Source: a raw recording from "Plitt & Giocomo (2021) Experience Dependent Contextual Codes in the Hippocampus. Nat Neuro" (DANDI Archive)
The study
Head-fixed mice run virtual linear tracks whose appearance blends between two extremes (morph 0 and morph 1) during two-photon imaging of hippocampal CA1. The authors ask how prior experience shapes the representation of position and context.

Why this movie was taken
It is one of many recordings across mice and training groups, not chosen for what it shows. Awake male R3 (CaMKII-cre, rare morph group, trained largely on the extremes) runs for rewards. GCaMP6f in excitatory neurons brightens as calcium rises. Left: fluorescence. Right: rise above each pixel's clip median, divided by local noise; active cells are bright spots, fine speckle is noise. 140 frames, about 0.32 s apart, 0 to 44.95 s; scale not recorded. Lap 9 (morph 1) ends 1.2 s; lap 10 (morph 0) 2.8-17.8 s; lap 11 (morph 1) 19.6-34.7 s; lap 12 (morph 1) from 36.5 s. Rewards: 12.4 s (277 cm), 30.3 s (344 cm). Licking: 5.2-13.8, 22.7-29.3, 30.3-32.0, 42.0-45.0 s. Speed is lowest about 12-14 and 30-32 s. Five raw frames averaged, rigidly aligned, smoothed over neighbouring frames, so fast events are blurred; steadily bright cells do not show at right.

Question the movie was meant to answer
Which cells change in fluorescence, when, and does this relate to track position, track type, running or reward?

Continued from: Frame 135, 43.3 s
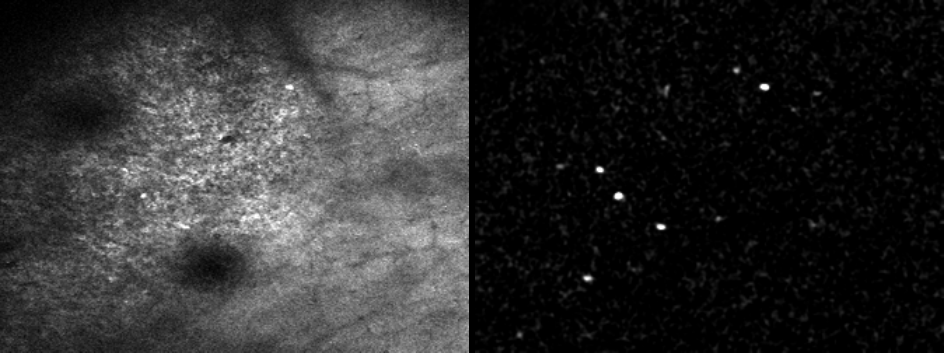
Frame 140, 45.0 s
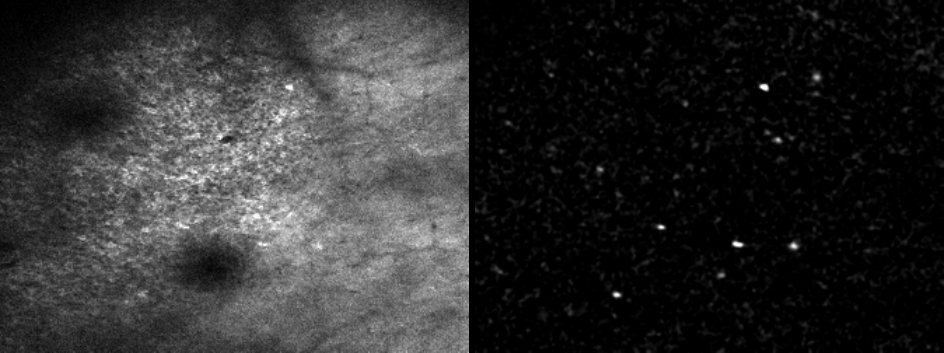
CA1 hands its left-side group over to cells lower in the layer while one cell keeps bursting. The lower-left cell is almost lost by 43.7 s, and the left-central pair dims after 44.0 s to faint traces by 45.0 s; the cell to their lower right fades more slowly. Two cells right of the lower dark patch and one at lower left emerge at 44.0 s and are strong by 44.3 s. The upper-right edge cell dips at 43.7 s, then recovers, supporting repeated bursts, while a close neighbour peaks briefly during the dip.

Licking continues through this handover without reward, so neither dictates each onset. The left-central pair is the same pair that fired on lap 11. There they appeared about 4.5 s after licking began; here they followed it by about 1 s or less, yet at track positions within roughly 40 cm, so position on the morph 1 track fits better than licking onset. What follows differs: the lower-right cells and the edge cell that fired after the pair on lap 11 occupied other sites, and the edge cell then was the touching neighbour of this one. The recording stops before any reward, so a third reward lull cannot be tested.

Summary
CA1 pyramidal cells represent a journey through small groups that fire in turn, reported here by brief GCaMP6f rises in a mostly quiet layer. About ten cells lead late in lap 9 (0.0 s), and others replace them within about a second. Similar handovers run through lap 10 (4.2-11.0 s and 15.8-17.8 s), lap 11 (20.0-29.8 s and 32.7-34.9 s) and lap 12 (37.8-45.0 s). Most cells are bright for a second or less. A few stay bright for longer, probably through repeated bursts, such as the upper-right edge cell from 40.4 s to the end.

The population falls nearly quiet around each reward, near 12-14 s and 31 s, and resumes with running. At each stop a different lone cell stays bright. Adjacent cells often fire at different moments, in line with the lack of any map of firing place across CA1 tissue (PMC12933062).

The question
The movie answers partly. Position has clear support: from about 33.0 to 35.6 s CA1 repeats, cell by cell and in order, the sequence of 0.0-2.3 s, at the same time relative to the ends of two morph 1 laps. Mid-track repeats are looser: three left-side cells recur on laps 11 and 12, 10-40 cm earlier on lap 12. A far-left cell fires near 135-175 cm on laps 10, 11 and 12, and a top cell near 50-60 cm on laps 10 and 12, so some fields seem to ignore morph. Track type is suggested but not settled: the end-of-track set of laps 9 and 11 is missing at the end of lap 10, run at similar speed, but this is one morph 0 lap and reward position differed too. Running is related to overall activity: the number of bright spots rises with speed (rank correlation about 0.6), and is lowest in the two stops. Reward alone is a poor explanation, since the lap 10 lull precedes it, and turnover continues with and without licking.

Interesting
1. The gap sequence recurs in all three gaps (1.6-2.6, 18.4-19.1 and 35.2-35.9 s). Its early cells are shared mainly after morph 1 laps, its later cells after either morph and before either next morph, so it does not simply announce the coming lap (fairly confident). In another task, CA1 sequences anchored to reward extended sparsely between laps (PMC12229899). All three gaps were run near 60 cm/s, so time and distance cannot be separated; varying the gap's duration would help.

2. A lower-right cell stays bright at 12.9-14.2 s at 277 cm, and a lower-left one at 31.4-32.3 s at 343 cm, while nearly all others are quiet. They could signal location at rest, as CA1 cells can at reduced rates (PMC13400744), or reward on that track (low confidence, one event each). Moving or omitting rewards and adding unrewarded stops would test this.

3. The upper-right edge signal is probably two touching cells. The lower is active at 29.4-30.7 s and 32.0-33.0 s. The upper is active at 5.5-6.8 s on lap 10, near 25.9 s and 33.0-33.3 s on lap 11, and from 40.4 s on lap 12 (fairly confident). The upper cell thus fires at roughly 115-155, 235, 390 and 170-305 cm, which may mean a broad, multiple or shifting field. Plotting each cell against position over many laps would distinguish these.

